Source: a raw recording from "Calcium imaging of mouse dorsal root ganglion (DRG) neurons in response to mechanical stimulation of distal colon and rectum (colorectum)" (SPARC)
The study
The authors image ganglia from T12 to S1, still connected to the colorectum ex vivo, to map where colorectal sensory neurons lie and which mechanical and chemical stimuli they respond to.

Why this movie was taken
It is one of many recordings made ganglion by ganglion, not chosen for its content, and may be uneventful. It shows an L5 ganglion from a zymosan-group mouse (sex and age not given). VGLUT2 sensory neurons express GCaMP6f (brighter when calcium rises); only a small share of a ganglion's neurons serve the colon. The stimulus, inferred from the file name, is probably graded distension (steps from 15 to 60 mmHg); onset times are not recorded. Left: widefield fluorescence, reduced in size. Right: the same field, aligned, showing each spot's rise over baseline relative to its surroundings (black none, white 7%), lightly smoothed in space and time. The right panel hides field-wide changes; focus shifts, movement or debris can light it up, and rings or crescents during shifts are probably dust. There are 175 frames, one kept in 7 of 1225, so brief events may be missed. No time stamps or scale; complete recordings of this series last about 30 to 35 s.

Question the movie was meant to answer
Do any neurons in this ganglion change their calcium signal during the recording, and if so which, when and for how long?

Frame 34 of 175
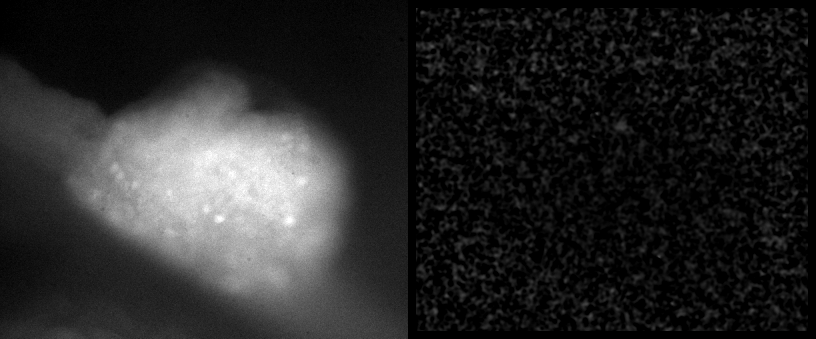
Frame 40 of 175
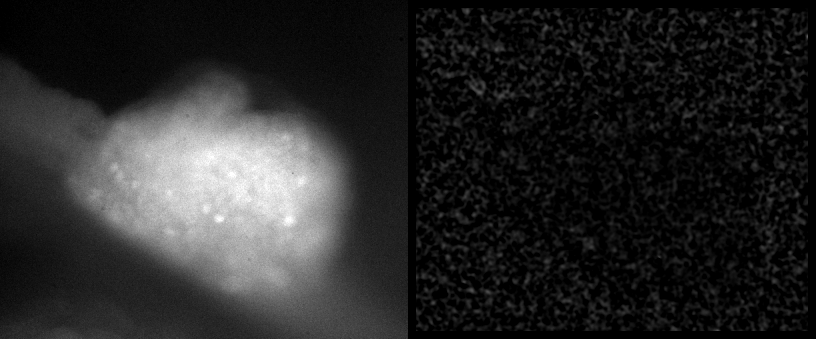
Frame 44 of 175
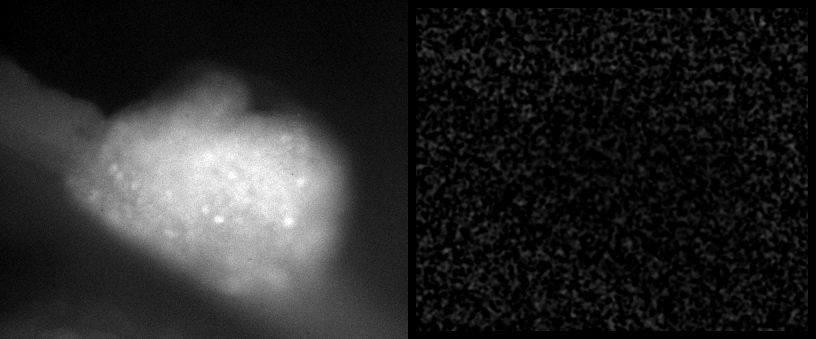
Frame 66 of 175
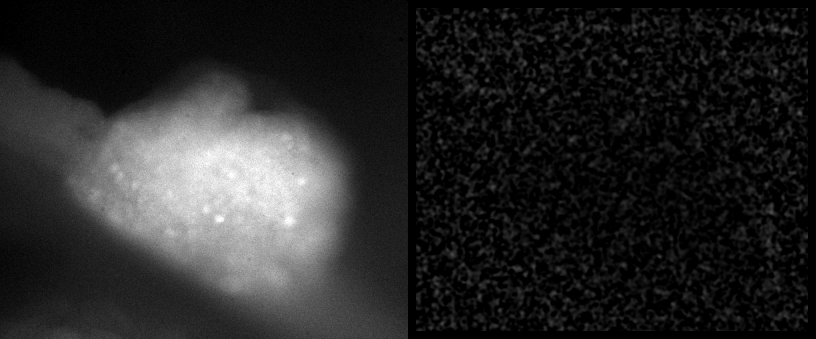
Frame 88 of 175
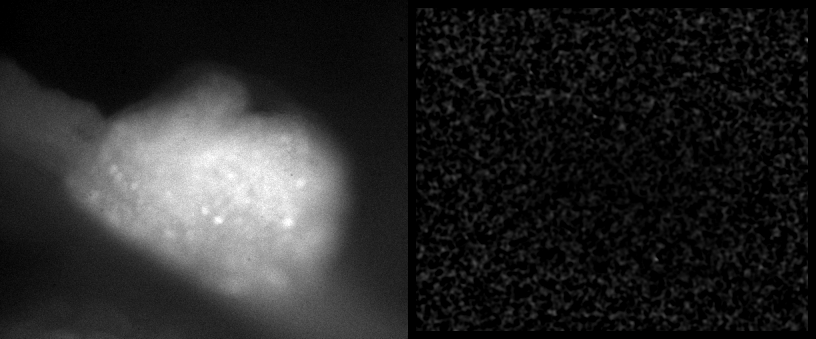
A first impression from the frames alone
The notch neuron is more active than the notes recorded, and its events cluster after frame 109. Seen: the site lights at the same place on the sheets at frames 34, 110 and 150, and also at 130 and 135, which the notes and summary missed. With the noted 122-124 and 173-174 signals, there is one clear event in the first 60% of the movie and several in the last 40%. The approximate centres (112, 123, 130-135, 149, 173) become more widely spaced. Known: short spike bursts load a sensory soma with calcium for some tenths of a second. Inference: this could be a cell switched on late, firing short bursts at lengthening intervals as an adapting or after-discharging afferent might, instead of following long pressure steps. Against this, the 32-34, 110-114 and 130-135 signals fall close to ganglion shifts. The strongest event, at 149, does not.

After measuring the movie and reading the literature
One ganglion neuron flashes throughout the recording
A single neuron in this sensory ganglion gave 19 small, brief calcium flashes spread over the whole recording rather than switching on late, and whether some of them were triggered by the start or end of gut distension cannot be settled.

What cannot be tested comes first: there is no unstimulated recording, valve log or full-rate trace here, so the cause of this activity is inferred. The test of an independent rhythm came out against it.

The notch site is a real neuron-like signal. A compact soma-sized spot in the raw fluorescence brightens by 1-4% and fades within two or three frames, 19 times in this one movie. Against 196 matched control spots it has twice the variation and eleven strong onsets where controls never exceed two. It survives without motion correction of the trace (18 of 19 events) and appears in both panels, so display or processing did not create it.

The first reader was right that the cell is more active than noted, and right about every frame named. The main pattern is not supported. Eleven of 19 events fall in the first 105 frames, as an even rate predicts, and late intervals do not lengthen. Leaving out step edges, 6 are early and 7 late (P=0.30). In the reader's favour, four of the five largest flashes are late (P=0.087), which probably gave the impression.

The ganglion reveals the probable stimulus: four 24-frame displacements with 9-frame returns, fitting the published four 5-s pressure steps. The cell shows no sustained rise in any step and goes on after the last; 8 of 19 events fall within steps against 10.4 expected. So it does not follow steady pressure. Whether it responds to pressure changes is open. Six of eight step edges have an event within one frame (P about 0.04), but five of eight (P=0.097) without motion regression, and 13 of 19 events lie away from edges and are just as large.

Between frames 33 and 73 intervals are 8, 8, 7, 9 and 8 frames, a run found in 0.6% of random trains. But four of these six events sit at edges, and blanking edge frames removes the spectral peak (P=0.73). Rhythm is not established. The flashes are also briefer than the published single-spike transient, so their spike content is unverified.

The best reading is mostly ongoing firing of one sensory neuron, with an edge response as the main rival. Movement is unlikely: controls do not change at edges and the largest flash, at 149, occurs in still tissue. One of five other movies opened, from a saline mouse, has a cell with similar repeated flashes, so nothing ties this to zymosan; colonic origin is not shown. The same ganglion's other focal plane does not show the cell.

I found no account of ongoing firing in the source paper. Spontaneous transients in DRG somata are published in vivo, proved by nerve block (PMC11017743). What is left is one more, unproved, case in a new preparation.

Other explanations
1. Rapidly adapting on/off mechanical response, or spikes from traction on nerve or root, plus background firing: about 0.27. For: edge coincidence above, including the frame-33 event at the first return; the 8-frame spacing vanishes when edges are blanked. Against: 13 of 19 events are away from edges; edge and non-edge events are equal in size (1.89 vs 1.81%, P=0.90); no clear response at 98 or at the largest onset, 106; the frame-7 hit precedes its step. A free 8.25-frame comb matches 5 of 6 early edges at 27.5% of phases, so the coincidence is not decisive.
2. Movement, focus or dust: about 0.04. Against: matched controls show no edge excess (mean |w| 0.77 vs 0.79); displacements last 24 frames, flashes 2-3; the largest flash (149) has no movement. Dust does light other points at 113 and 123.
3. Cell switched on late at lengthening intervals (first reader): about 0.03. For: 4 of the 5 largest events late. Against: even event rate, no steady lengthening.
4. Pump, lamp or field-wide pulsation: about 0.01. Against: nothing else correlates.

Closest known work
Nearest: PMC11017743 (opened at passages): spontaneous calcium transients in mouse L4 DRG somata in inflammatory pain, silenced by lidocaine. Same: ongoing transients in DRG somata. Differs: in vivo, GCaMP6s, paw/knee inflammation, nerve block as proof. Left as new: only that one L5 cell in an ex vivo colorectum-DRG preparation does something similar, without that proof.
PMC6513768 (opened at passages): same laboratory and kind of preparation; single-spike GCaMP6f transients usually >3%, back to baseline in 1-2 s; evoked activity, no passage found on spontaneous activity.
PMC7991386 (opened): source paper.
PMC2895510 (opened at passages): ongoing firing in intact cutaneous C fibres after nerve injury.

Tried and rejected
Late clustering (P=0.51; edges excluded P=0.30). Lengthening intervals (not seen). Enrichment in steps (8 of 19, P=0.91 for excess). Independent rhythm (lost after edge blanking). Lyr1 as a simultaneous view: step displacements match in frames 1-48 and 130-175, but jitter correlations are mostly low and one is 0.97 over only seven frames, so undecided; its registration is unstable at 49-129. First pass on the four stacked-panel movies cropped wrongly, repeated correctly. Exponential deconvolution was weak and not relied on.
Could processing produce it? Display: no, since the unprocessed left panel shows nearly the same events. Motion regression: no, 18 of 19 remain without it. One-in-7 sampling cannot create a spatially confined flash but can hide or alias its timing.

